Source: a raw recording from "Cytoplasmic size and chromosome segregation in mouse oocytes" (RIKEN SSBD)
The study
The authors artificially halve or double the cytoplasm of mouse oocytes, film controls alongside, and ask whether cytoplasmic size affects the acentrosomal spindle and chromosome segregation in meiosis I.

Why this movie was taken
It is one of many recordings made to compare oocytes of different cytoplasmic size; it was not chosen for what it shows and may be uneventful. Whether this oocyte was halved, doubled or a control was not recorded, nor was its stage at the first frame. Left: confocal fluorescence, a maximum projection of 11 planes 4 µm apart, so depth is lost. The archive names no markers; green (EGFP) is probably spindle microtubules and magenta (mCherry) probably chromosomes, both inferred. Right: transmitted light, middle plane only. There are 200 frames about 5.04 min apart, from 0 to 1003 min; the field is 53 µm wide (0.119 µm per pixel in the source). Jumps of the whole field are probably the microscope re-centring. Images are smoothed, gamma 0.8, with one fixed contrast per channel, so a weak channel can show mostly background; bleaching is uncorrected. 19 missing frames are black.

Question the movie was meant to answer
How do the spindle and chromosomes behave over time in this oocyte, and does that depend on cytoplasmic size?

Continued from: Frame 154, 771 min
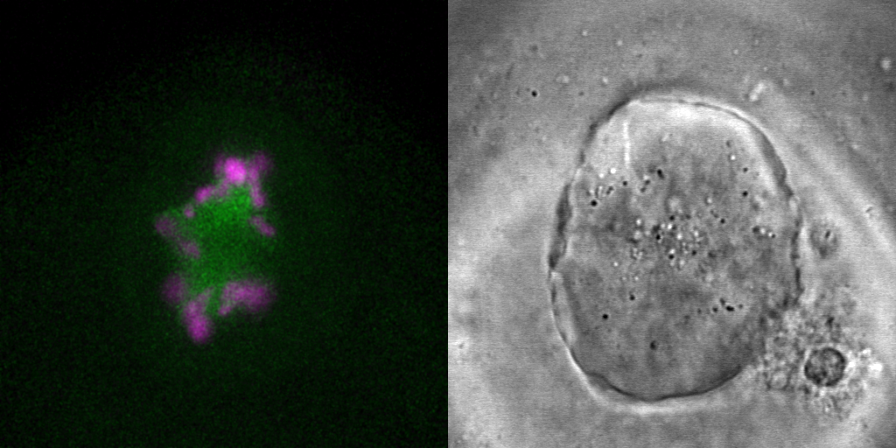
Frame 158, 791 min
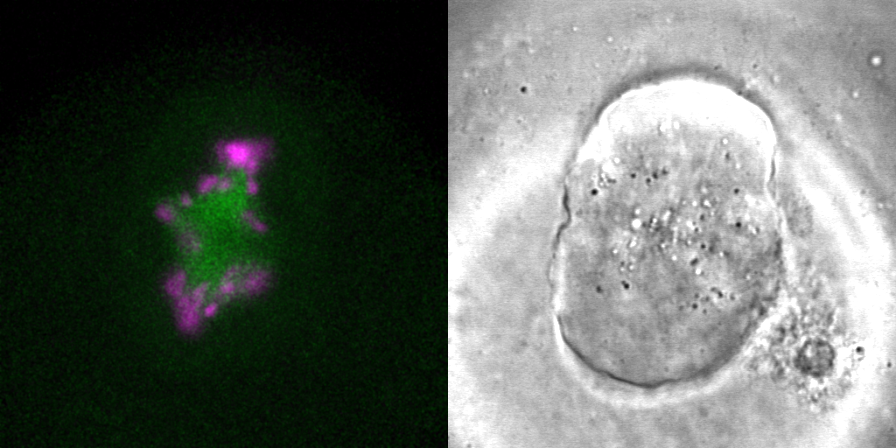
The probable polar body is reshaping its cortex around a granule-poor cap, while its chromosome groups keep edging apart without a clear anaphase. The shoulders below the cap draw in progressively from 776 min. By 791 min the cap bulges as a dome about 21 µm wide above a body about 27 µm wide, while cell length stays near 36 µm. The upper chromosome group lies near the dome's base. In mouse eggs, chromatin-derived Ran-GTP builds an actin cap flanked by a myosin II ring, and a similar local contraction is likely here. Rolling or abnormal blebbing could look similar, and the focus change exaggerates the cap's brightness.

The paired indentations are still shallow and do not establish cytokinesis. The two groups lie about 15 µm apart at 791 min, up to 1 µm more than at 771 min, and the chromosomes together span about 23 rather than 22 µm. Flank bodies remain and no bundled midzone appears. The upper group looks more compact, perhaps from clustering or overlap. The spreading is too slow and incomplete to call anaphase, but spacing is no longer fixed, so a gradual exit from the meiosis II-like state is possible.

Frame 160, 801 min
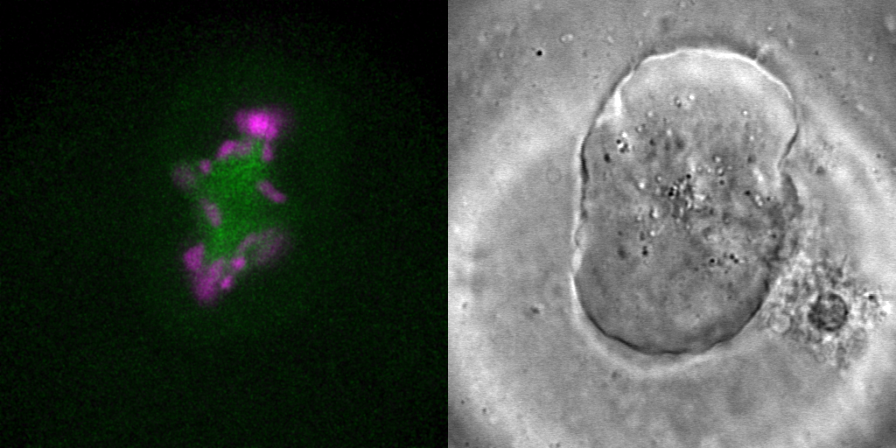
The probable polar body tightens its cortex on one side below the granule-poor cap, but its chromosomes still neither align nor part cleanly. The indentation on that flank deepens from barely visible to about 2 µm with a sharper corner, while the opposite flank shows only a shallow step and small wrinkles. It lies level with the microtubule core, between the upper and lower chromosome groups. Local actomyosin contraction is likely, perhaps a lopsided attempt at a furrow, although rolling or a different focal plane could sharpen it too. The cap still opens broadly into the cell, roughly 23 µm across at the indentation, so no division is established.

The two groups hold at about 15 µm apart over these ten minutes, keeping the spread gained since 756 min, and bodies remain along both flanks of the core. A flank body fades while a neighbour becomes clearer, which suggests slight turning or depth change rather than directed transport. There is no bundled midzone. The meiosis II-like state may therefore continue, but the earlier spreading leaves room for a slow exit in which cortical contraction and chromosome separation are linked.

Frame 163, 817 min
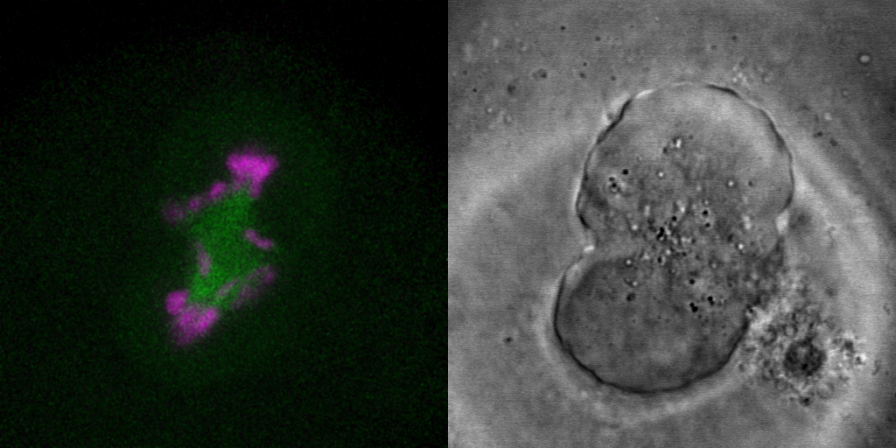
The probable polar body now contracts its cortex on both flanks and becomes two-lobed while its chromosome groups move further apart. The flank that had only a step at 801 min starts to indent by 806 min, then sharpens into a notch about 2–3 µm deep by 817 min. From there a curved edge runs roughly 6 µm inward, probably a membrane fold. The first indentation persists without clear deepening, so my one-sided reading no longer fits.

The notches lie near the level of the microtubule core, and each main chromosome group projects into its own granule-poor lobe, with granules concentrated between. Chromatin-derived Ran-GTP may pattern two cortical caps, with actomyosin contracting between them. Cell length stays near 36 µm and the neck remains over 20 µm wide, so this is shallow furrowing or pseudocleavage; rolling may contribute.

The groups' centres go from about 15 to 16 µm apart, their dense masses reach about 19 µm, and the core narrows from about 9 to 7 µm. This continues the slow spreading that began near 756 min and fits a gradual, disordered anaphase-like separation. Elongated bodies persist on both flanks and no tight midzone bundle forms, so clean anaphase II is not shown, and turning could add to the spread.

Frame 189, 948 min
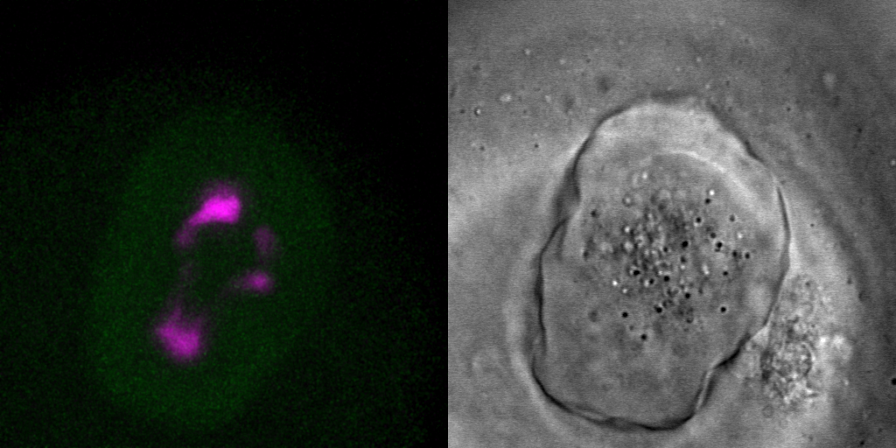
The large sister cell has probably left its meiosis II-like state, attempted cytokinesis and failed. From 837 to 882 min the notches deepen into a true furrow and the neck narrows from about 23 to 14 µm. By 862 min the broad microtubule core has become a brighter, curved bundle, about 15 µm long, crossing that neck. This resembles an anaphase midzone guiding actomyosin contraction, so my pseudocleavage reading was too cautious.

Chromosome segregation remains abnormal. The main masses stay about 20 µm apart, the bundle does not lead squarely to the upper one, and bodies or thin chromatin strands remain between them.

The bundle dims by 902 min while the furrow relaxes, leaving one wrinkled cell by 927 min. By 948 min organized microtubules are gone and the diffuse cytoplasmic signal has risen, consistent with disassembly; chromosomes still in view make depth loss less likely. Falling Cdk1 activity could explain this exit, while chromatin in the neck or a weak midzone may have destabilized the furrow. Chromosomes now look blurred and closer, about 16 µm apart, but no nuclei are evident.

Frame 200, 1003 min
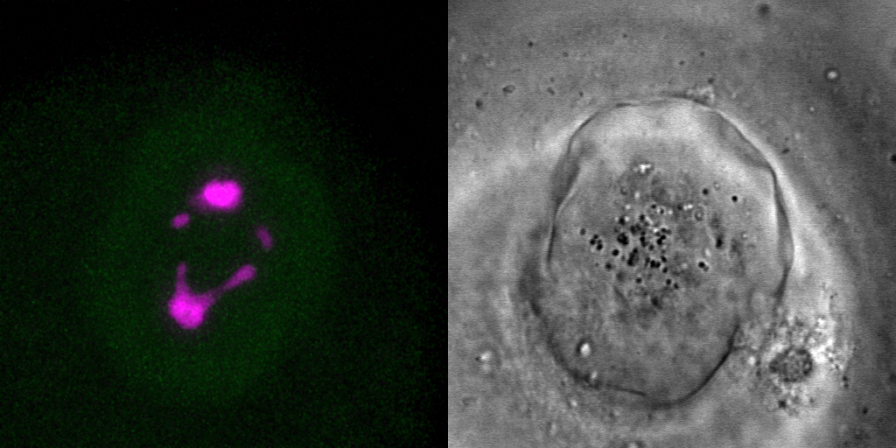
The large sister cell remains undivided and is rounding up after its failed cytokinesis. Its notched outline smooths gradually and its length falls from about 39 to 37 µm, with folds left on the flanks. Relaxing cortical actomyosin probably explains this, although rolling could contribute. No microtubule array or new furrow appears, so the cell gives no sign of rebuilding a spindle.

The main chromosome masses draw together slowly, from about 16 to 14.5 µm by 993 min. Without a visible spindle, they are probably carried by relaxation of the surrounding cytoplasm, though tilt could also shorten the gap. A focus jump sharpens the chromatin at 1003 min, so the blur I noted at 948 min was at least partly optical and not evidence of decondensation. The chromatin still looks compact: two strands extend from one mass, and isolated bodies persist on both flanks. The strands could be chromatin bridges or overlapping chromosomes. No nuclei are evident, so the recording ends with meiotic exit incomplete or stalled and the chromosomes unevenly scattered. This cell alone cannot show whether cytoplasmic size caused that outcome.

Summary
Mouse oocytes build a centriole-free spindle from chromatin signals and microtubule-organizing centres, then divide asymmetrically at the cortex. Here the nucleus broke down at about 10 min. Chromosomes spread over an apolar microtubule ball (66–131 min), which elongated into a probably bipolar spindle by 171–192 min. Chromosomes formed only a broad band before anaphase I began between 368 and 373 min, with the spindle lying along the cortex; two cortical lobes rose over it by 378 min. By 413 min one lobe had merged back into the oocyte. The spindle swung and narrowed at its waist through 454 min, and its bridge was gone by 489 min, though severing was never resolved.

The probable products were the oocyte, which built a bipolar meiosis II spindle with a chromosome band (575–580 min), and a broad polar body about 35 µm across face on. The latter never aligned its chromosomes. Its groups drifted apart slowly from about 756 min (12 to 18 µm by 847 min), it furrowed around 837–882 min with a bundled midzone, relaxed by 927 min, lost organized microtubules and ended undivided at 1003 min.

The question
The movie answers the first half partly and the second half not at all. Meiosis I ran from nuclear breakdown to anaphase in roughly 6 h (10, 101, 257, 358 and 373 min), without an obvious laggard from 378 to 403 min; two other oocytes of the set took about 7 h. Tilt and projection prevent judging alignment closely, and without kinetochore labels or counts, correct segregation is not shown. The stray body near the midzone at 464 min later rejoined its set. The oocyte reached an ordered meiosis II spindle, but its state after about 600 min is unknown because it left the imaged depth. Size dependence cannot be tested: the cell exceeds the field, all treatments are unrecorded, and one cell offers no comparison. The later failure concerns the probable polar body, not the oocyte's meiosis I.

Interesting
First, anaphase came before the cortex bulged (373, then 378 min), and of the two bulges one was then chosen (413 min). In meiosis II, outward cortical attraction of both chromatid sets plus furrow contraction is unstable and spontaneously picks one side [PMC8448345]; the same could act here in meiosis I. I am fairly sure of the geometry, less of the cause. Actin and myosin II imaging, with local Cdc42 or RhoA inhibition, would test it.

Second, the two sister sets behaved differently: the oocyte aligned its chromosomes while the polar body made a three-armed array with chromosomes at its tips (519 min), then a ring (585–605 min). Polar bodies in two other oocytes of the set also build arrays without a clear plate, so this may be ordinary for that small, flattened cell. Chromosome-arm ejection may outpace pole formation, perhaps from too few organizing centres. The disorder is clear, the mechanism speculative. Pericentrin and kinetochore labels, plus kinesin-4 depletion, would help.

Third, this cell attempted division with scattered chromosomes, its groups beginning to part about 4.5 h after its array formed and its furrow deepening 1.5 h later (756, 837–882 min). That slowness suggests a gradual loss of arrest, through checkpoint slippage or declining Emi2, rather than a sharp anaphase. I am moderately confident that it left meiosis; degeneration remains possible. Cyclin B and securin reporters, Mps1 inhibition and added Emi2 would distinguish these, and a chromatin-bridge marker could explain the furrow's failure.

